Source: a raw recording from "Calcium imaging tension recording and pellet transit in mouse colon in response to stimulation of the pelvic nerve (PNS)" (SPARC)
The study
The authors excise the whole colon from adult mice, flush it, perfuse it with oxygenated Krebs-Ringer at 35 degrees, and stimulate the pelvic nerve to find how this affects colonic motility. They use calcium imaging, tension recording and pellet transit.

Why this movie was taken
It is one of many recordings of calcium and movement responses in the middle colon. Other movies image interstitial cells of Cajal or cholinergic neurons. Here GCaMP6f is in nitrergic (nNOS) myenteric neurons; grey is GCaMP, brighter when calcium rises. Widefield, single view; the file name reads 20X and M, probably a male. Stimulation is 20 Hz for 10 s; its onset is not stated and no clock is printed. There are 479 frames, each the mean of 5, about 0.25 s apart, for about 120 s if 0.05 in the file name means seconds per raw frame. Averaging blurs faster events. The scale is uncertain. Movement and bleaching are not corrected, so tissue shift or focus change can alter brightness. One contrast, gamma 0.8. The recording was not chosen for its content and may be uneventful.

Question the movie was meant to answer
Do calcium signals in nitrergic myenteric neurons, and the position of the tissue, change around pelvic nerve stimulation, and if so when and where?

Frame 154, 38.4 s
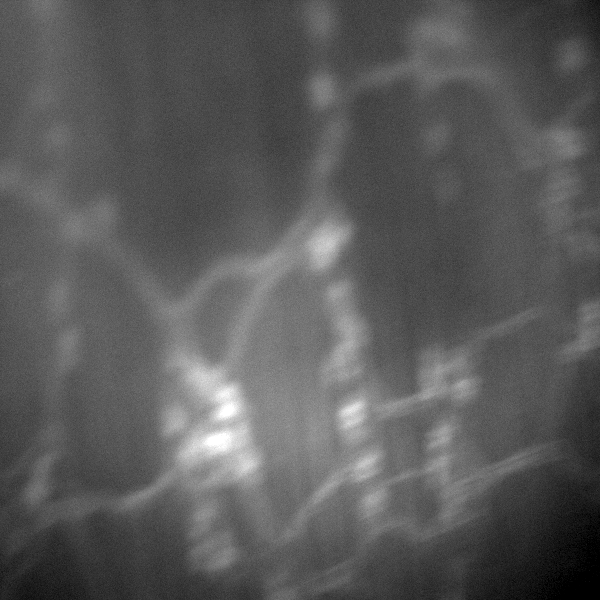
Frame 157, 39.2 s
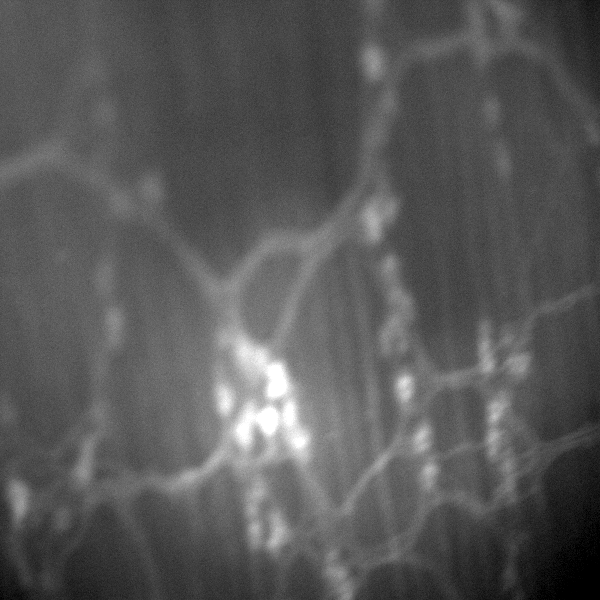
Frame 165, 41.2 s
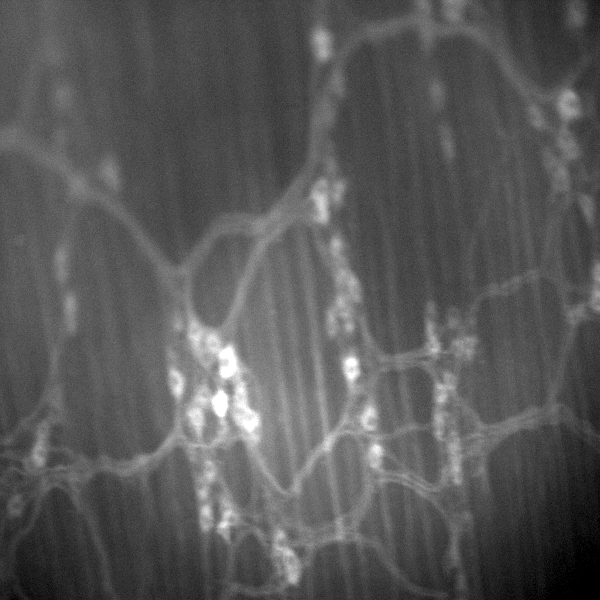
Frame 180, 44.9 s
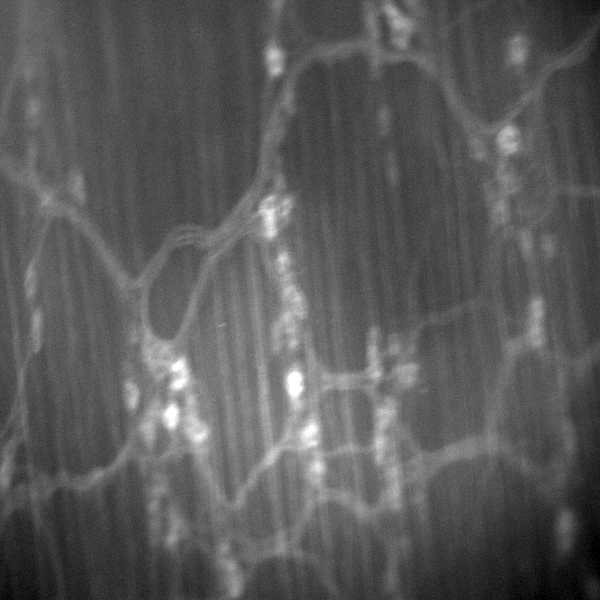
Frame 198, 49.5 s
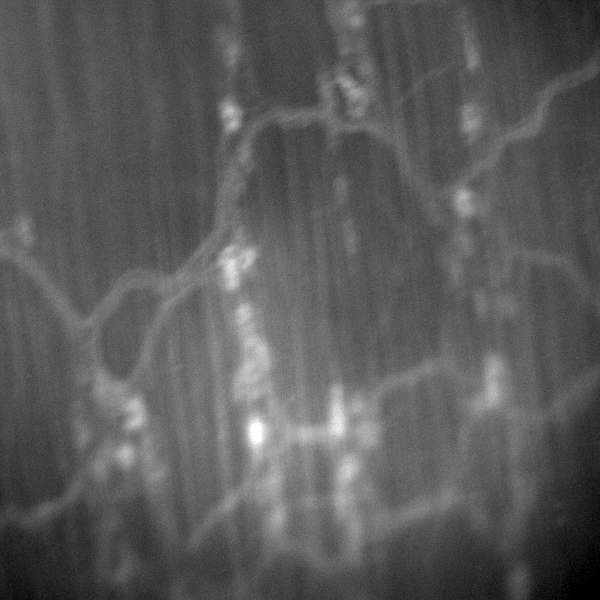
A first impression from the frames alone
Only a minority of nitrergic neurons show a sustained calcium rise, beside neighbours that do not change. Seen: at about 39-47 s some neurons are 1.4-2.3 times brighter than at rest (values from the notes), while neighbours at the same depth and in the same light keep dim nuclei and ordinary brightness. This is clearest in the still, sharp frames at 42.4-43.5 s. Known: colonic nNOS neurons include inhibitory motor neurons and descending interneurons, and these can behave oppositely in spontaneous motor complexes (PMC4639702). Inference: pelvic drive, or a motor complex it triggers, recruits one functional class. Stimulus onset is unmarked and cell class is unknown.

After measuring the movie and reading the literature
Only some inhibitory gut neurons light up
In one recording of a mouse colon contracting around pelvic nerve stimulation, about 10 of 38 tracked nitric-oxide-making neurons brightened well above rest while cells close by did not, a kind of split that a 2025 paper from the same university already describes.

Nitrergic myenteric neurons include cells that relax muscle and cells that signal along the gut, so a contraction need not engage them all. The first reader saw a minority brighten at about 39-49 s. In this one movie that is real, with limits.

The limits come first. No stimulus log, repeat of the same field, hexamethonium test or cell identification was available, so cause and cell class are untested. The typical cell also rose (median 1.20 times rest), and against that median only 3 of 38 cells exceed 1.5 times. The same general drift appears late in the movie, so it may not be calcium. Other nNOS movies gave no measured repeat: 0 of 3, one suggestive by eye but not by contrast.

What stands is cell-to-cell difference. I tracked 38 somata and corrected each for local background. In sharp frames f169-176, 10 of 38 exceed 1.5 times rest; the count is 8-12 across six settings, with 7 cells passing in all and none passing in the rest windows. Seven of the 10 sit within 25 pixels of a cell below 1.25, such as C2 1.78 beside C4 0.95. Responders' nuclei fill while neighbours' stay darker, and response does not follow field position. Focus or lighting alone cannot make adjacent cells diverge so. They do explain part of the blurred brightening at f154-161, and clipping hides L5.

The interpretation is partly supported. The probable source paper stimulates 30 s into each video, f120 if true here. Tissue shifts from about f138-143, and most responders rise from f150-157. From f121 to f140 no cell exceeds 1.25 times the preceding level, although a general change of about 5% cannot be excluded. The rise thus goes with the contraction more than with the stimulus. Whether the nerve evoked that contraction is inferred; two of three other nNOS movies also moved before f120. That responders form one functional class is not shown.

The pattern is already described. Debnath et al. (PMC11937701, Reno) report 52.6% 'off' and 39.6% 'on' nitrergic neurons, the latter starting just after movement onset and lasting 10-12 s or longer, plotted in Figure 8B by its caption. Opposite behaviours were reported earlier (PMC4639702). I found no nitrergic numbers for pelvic stimulation in the passages read, though the Introduction asserts the same subtypes. What remains new is one pelvic-stimulated example.

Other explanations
1. Focus, glow, clipping or illumination as the sole cause: about 5%. It probably explains the shared 20% rise and much of f154-161. It does not explain adjacent cells diverging in sharp frames or filled nuclei. An earlier 115 px movement (f41-56) raised no cell above 1.10x, but that control is imperfect: those frames are blurred (median contrast 0.85) and the later shift is larger (210 px). 
2. Direct pelvic drive of one nitrergic class: about 10%. It predicts an early rise; none above 1.25x at f121-140, with onset inferred. 
3. Spontaneous motor complex by coincidence, giving the same 'on' cells: about 15%, overlapping the main explanation. Other movies help only a little: 22_0523 moves strongly from about f160, but 22_0524 and 22_0124 also move before f120. 
4. Stretch-activated firing caused by the movement: about 15%, overlapping; not excluded. 
I withdraw my earlier statement that all three other movies start moving at or after f120.

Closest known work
PMC11937701 (opened; relevant sections read): same 'on' minority of nitrergic neurons beside others that stop or do not respond, in spontaneous and proximally evoked contractions. What is left as new: one pelvic-stimulated example, with nitrergic counts. 
PMC4639702 (opened; passages read): in nNOS-GCaMP3 mice some neurons reduce and others increase calcium transients during spontaneous complexes; no pelvic stimulation in the passages read. 
PMC6391068 and PMC8355373 (not opened; openings only): colon circuit mapping and motor synchrony, not a test of this point.

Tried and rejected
Whole-field mean does not show the event; it falls through the movie. A first tracking run printed nothing and was rewritten. Left-ganglion tracks went wrong after tissue left the field, so late frames were re-anchored at f426 and f206-329 excluded. Soma/background ratio without subtraction gives smaller values, up to 1.6x. Subtracting background without division gives 8 of 38. Normalising to the median cell leaves 3 of 38 above 1.5x in the main setting. 'Off' cells: the lowest neighbours (0.77-0.86) lie within the range of rest and movement windows, so inhibition is not claimed. Responders had lower resting contrast (rho -0.50), possibly clipping or regression to the mean. Late frames f468-474 show a general drift to a median 1.20x, the same size as the shared rise at f169-176. The 22_0524 repeat failed on contrast. No duplicate frames. Projection: none used. Averaging of 5 raw frames smears movement and hides fast activity but cannot make neighbouring cells diverge for seconds. The one-contrast 8-bit display clips bright cells, which understates them. Excerpting: no gap in the 479 frames was seen.

